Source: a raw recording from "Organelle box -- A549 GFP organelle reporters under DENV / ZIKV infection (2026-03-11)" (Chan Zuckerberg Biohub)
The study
Live A549 human lung adenocarcinoma cells, each well carrying one GFP-tagged organelle marker, were imaged in 3D every 6 h on a spinning-disk confocal in two uninfected wells, a Dengue-infected well and a Zika-infected well. With this marker there are 17 uninfected, 9 Dengue and 9 Zika fields. Fields of one well may overlap and are not independent replicates.

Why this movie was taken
It is one uninfected control field, from well B6, for comparison with infected fields; it was not chosen for what it shows and may be uneventful. Left: GFP-tagged GOLGA2, a Golgi marker, as a maximum projection that may not span the cells' whole depth (gamma 0.7, fixed contrast; the brightest parts can saturate). Right: label-free phase of the same field, one plane, reconstructed from brightfield. No channel reports infection, and the machine-predicted nucleus and membrane channels are not shown. There are only 4 frames, at 0, 6, 12 and 18 h after the first; cells can move, divide or detach unseen between them. Filming began a few hours after virus was added to the infected wells; no dose is given. Scale 0.353 µm per pixel. No correction for bleaching, drift or focus was added.

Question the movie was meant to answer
Without virus, what do the GOLGA2 signal and the cells look like over 18 h, and what, if anything, changes?

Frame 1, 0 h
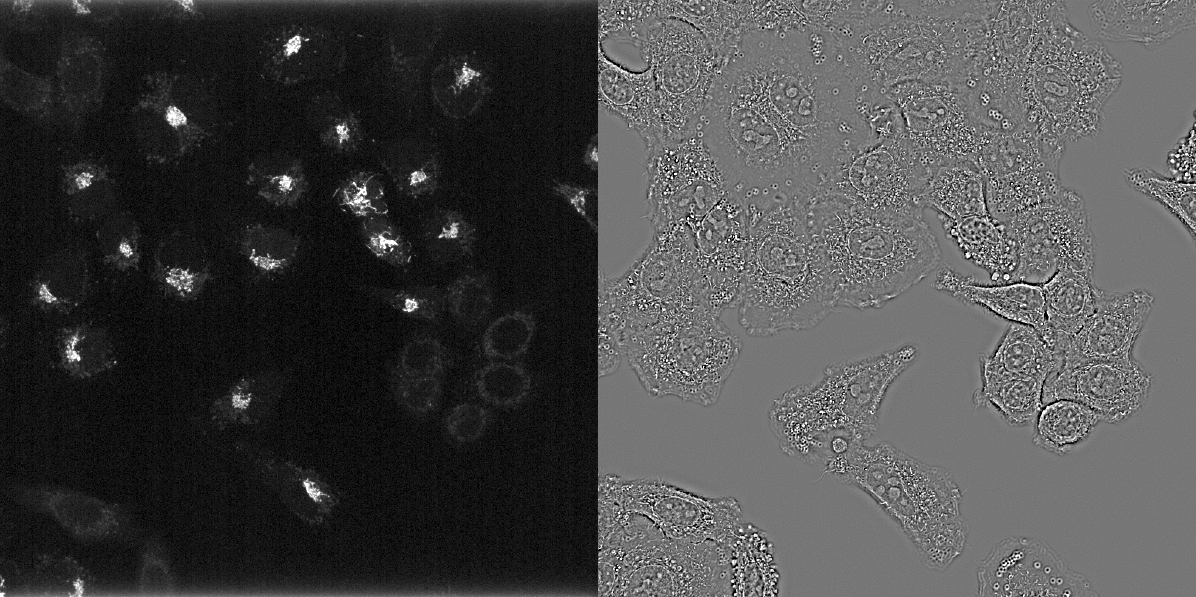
Most of these uninfected A549 cells are in an interphase state, each holding its Golgi as one compact cluster beside the nucleus. GOLGA2 (GM130) is a cis-Golgi matrix protein; in other work it helps tether vesicles arriving from the ER and, with GRASP65, supports ribbon linking (PMC9263219). Dynein normally gathers the ribbon along microtubules near the centrosome, and mitotic kinases break it up at division. Dengue and Zika replicate on ER membranes and send new virions through the Golgi, so this well supplies the baseline for judging any virus-linked change.

Golgi shape already varies without virus: GOLGA2 forms tight knots in many cells, a crescent along one nucleus, and open strands in two adjacent cells. Weak signal outside the ribbon may be a cytoplasmic or ER-Golgi pool, or background. About six cells at the free edge of the island, and a few others near the upper and lower left of the field, show only a dim rim around dark nuclei; these cells probably express little or no tagged protein, though a dispersed Golgi cannot be excluded.

In phase, the cells are mostly spread and adherent, with visible nucleoli and granular cytoplasm. One of the two strand-bearing cells is an exception: it is contracted and packed with vesicles at the rim of a notch in the sheet. The sheet lies beside open substrate, leaving room to migrate and divide. I see no clear mitotic figure.

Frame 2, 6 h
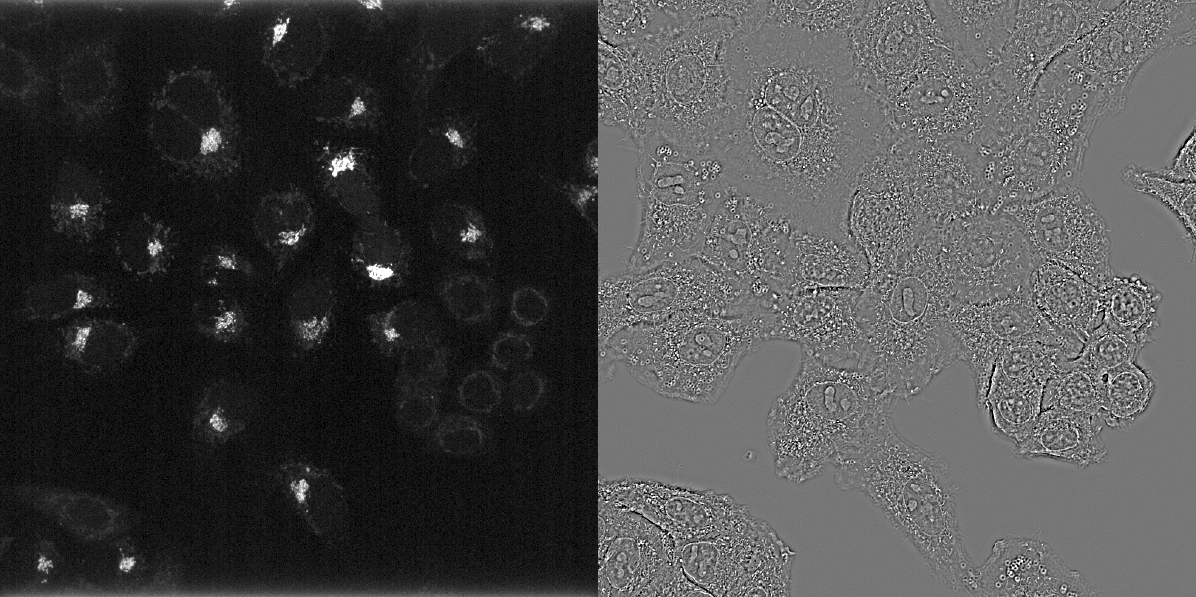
The uninfected sheet is migrating and probably proliferating, while most cells keep a compact juxtanuclear Golgi. Cells have spread across the notch of open substrate and now meet the elongated cells below, consistent with crawling into free space.

Golgi shape was remodelled most in the adjacent pair that held open strands of GOLGA2. The likely same cells now sit farther apart, their Golgi about 40 µm from each other instead of about 18 µm, each with a dense cluster on the side away from its partner. The partner that was contracted and full of vesicles has flattened into the sheet, so its Golgi gathered as the cell re-spread. Microtubule-based gathering after a recent division would fit, but identity is uncertain across 6 h and ordinary interphase remodelling is equally possible. Saturation prevents reading the brightness as more protein. A large cell with two nuclei still carries one cluster.

The dim edge group rises from about six to eight nuclei, several now small and paired; I infer divisions between frames, though arrivals could contribute. Their signal stays faint around intact nuclei, favouring low expression over mitotic Golgi dispersal. There is no widespread Golgi fragmentation.

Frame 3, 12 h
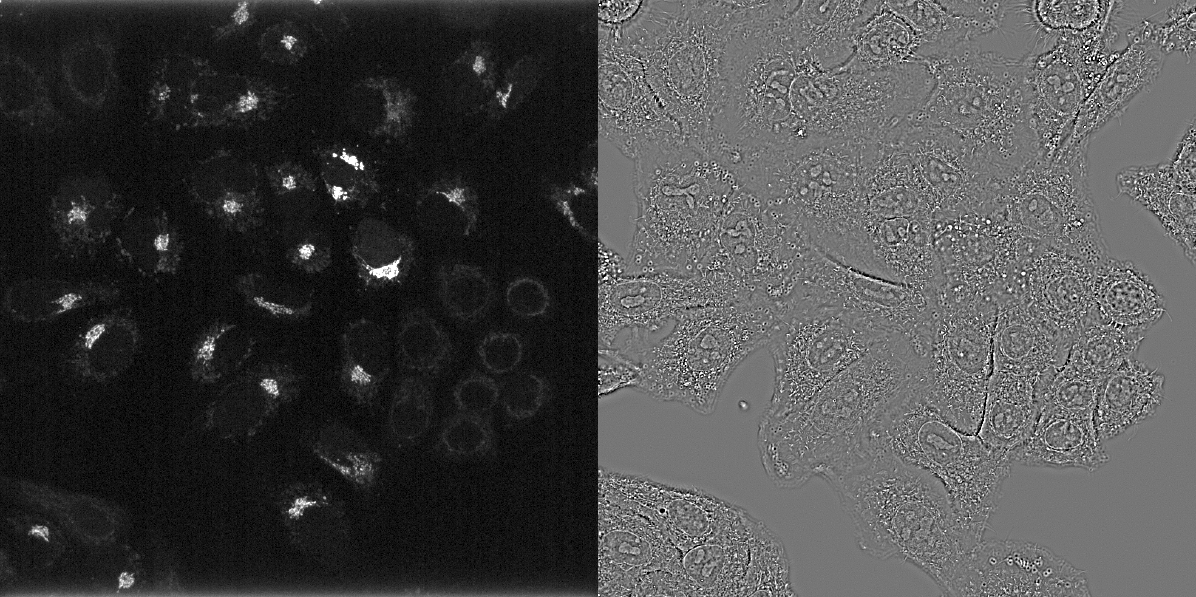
The uninfected sheet keeps spreading while individual cells reshape their Golgi, again without general fragmentation. Cells have filled more of the substrate below the island, and most still hold GOLGA2 beside an intact nucleus.

The two brightest cells, probably the same pair, now diverge. One wraps its Golgi around the nucleus as a crescent with thin arms; the other has two lumpy masses flanking what looks like one nucleus. Ribbon unlinking, which in other work occurs in G2 (PMC9263219), could produce that split, but strong tagged-protein expression or two overlapping cells could too. The likely binucleate cell now has a main cluster plus small patches across its nuclei. Two other spread cells hold loose GOLGA2, faint in one near the top and brighter in one among the lower cells. Such patterns therefore do not by themselves indicate infection.

The dim edge group stays at about eight nuclei but has mostly flattened, and its faint signal persists, further supporting low expression. Two rounded cells held by retraction fibres, one at the upper border and one at the upper left corner, may be mitotic or detaching; both are cut off by the field edge, and no chromosomes are resolved.

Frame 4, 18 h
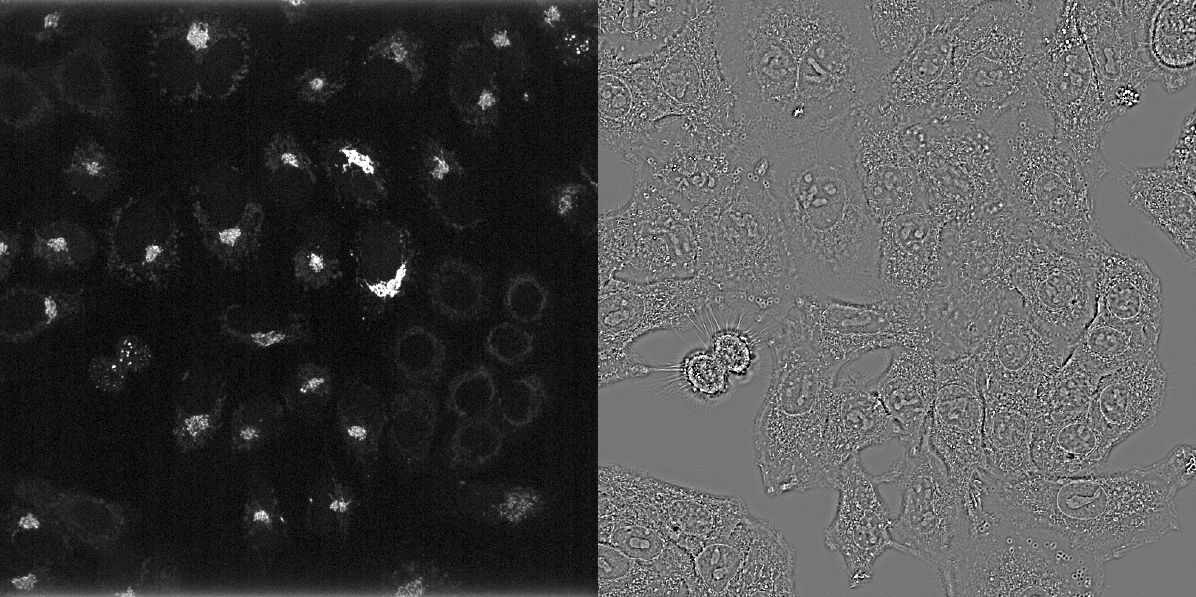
At least one uninfected cell is dividing, and its Golgi has been dispersed as expected for mitosis. Two rounded, touching cells, held by retraction fibres at the sheet edge, carry GOLGA2 as scattered puncta, consistent with daughters in late mitosis or cytokinesis. One shows roughly twice as many bright puncta as the other, from unequal inheritance or because part of one cell lies outside the imaged depth. A spread cell with a compact Golgi lay there at 12 h, probably the parent. Mitotic kinases are known to unlink and vesiculate the ribbon, which daughters rebuild; the larger puncta may be early reassembly. A rounded cell at the upper right also has scattered puncta and is probably mitotic.

Other divisions probably finished unseen. Among the lower cells, one nucleus about 18 µm across has given way to two neighbouring nuclei of about 12 µm, each cell with its own compact Golgi, and two narrow cells lie where one broad cell was. Migration could also bring cells in. Gaps have opened between these cells, although the sheet still gains ground overall.

Interphase remodelling appears reversible: the bright cell with two masses now seems to have one dense cluster, weakening the pre-division reading, and the binucleate cell has regathered its main cluster. The dim group still numbers about eight. Thus, without virus, fully scattered puncta are confined here to rounded cells, while most spread cells stay compact and a few are loose.

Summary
In these uninfected A549 cells, the Golgi is continually remodelled while usually remaining one compact structure. Other work shows dynein gathering the ribbon near the centrosome, with GOLGA2 supporting vesicle tethering and ribbon linking; mitotic kinases disperse it. At 0 h most cells hold a juxtanuclear knot, though crescents and open strands occur. By 6 h the strand-bearing pair, one of which was contracted at first, has probably spread apart with dense clusters, and cells are moving into open substrate. By 12 h the sheet covers more space; one bright Golgi forms a crescent and another two masses, while the probable binucleate cell's Golgi is looser. By 18 h these last two have largely regathered. A rounded pair joined at the sheet edge contains scattered GOLGA2 puncta, about twice as many bright ones in one cell as in the other, consistent with late division; projection depth could cause the difference. Another rounded cell, probably mitotic, also has puncta. Among the lower cells, smaller neighbours with compact Golgi suggest divisions already completed, and gaps have opened between them.

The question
This movie answers the question partly. Without virus, GOLGA2 stays mainly compact and juxtanuclear in spread cells at all four times, with no sheet-wide loss or fragmentation. Individual Golgi change shape in every interval, and a few spread cells hold loose GOLGA2 at 12 and 18 h. Fully scattered puncta appear in rounded cells at 18 h. Cells spread steadily, so that open substrate falls from about a third of the field to about a tenth; some of this may be arrivals. Proliferation is inferred in the dim group between 0 and 6 h and among the lower cells between 12 and 18 h, and a division is caught at 18 h. Infected wells should therefore be compared separately for rounded and spread cells. In BHK-21 and Vero E6 cells, both viruses expanded the GM130-labelled Golgi (PMC8648732). This field is not the whole baseline: other uninfected fields of this experiment also contain occasional spread cells with bright, persistently scattered GOLGA2. One field cannot define normal frequencies, six-hour gaps leave identities uncertain, and saturation prevents measuring the brightest Golgi. No viral effect can be judged here.

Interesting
1. The two brightest neighbours, probably the same pair, keep their Golgi on opposite, outward-facing sides at 6 and 18 h. They could be sisters retaining mirror-image polarity, or cells polarised by contact. Confidence is moderate for the arrangement, low for kinship. Frequent imaging with centrosome and nuclear markers would test this.

2. The dim edge group goes from about six to eight nuclei by 6 h, then stays near eight without gaining bright Golgi. It could be a clone with lost or silenced tag expression, but similar dim cells lie elsewhere in this field and in other uninfected fields, so the line may simply be mixed. Confidence is moderate for persistent dimness, low for clonality. GOLGA2 antibody staining, genotyping and lineage tracking would separate low tagging from true Golgi loss.

3. A probable binucleate cell mostly maintains one main Golgi cluster, loosening at 12 h and regathered by 18 h. Its nuclei may share one microtubule-organising centre, perhaps after failed cytokinesis. Confidence is moderate for one main cluster, low for cause. Membrane and centrosome imaging, then nocodazole washout, would test this.

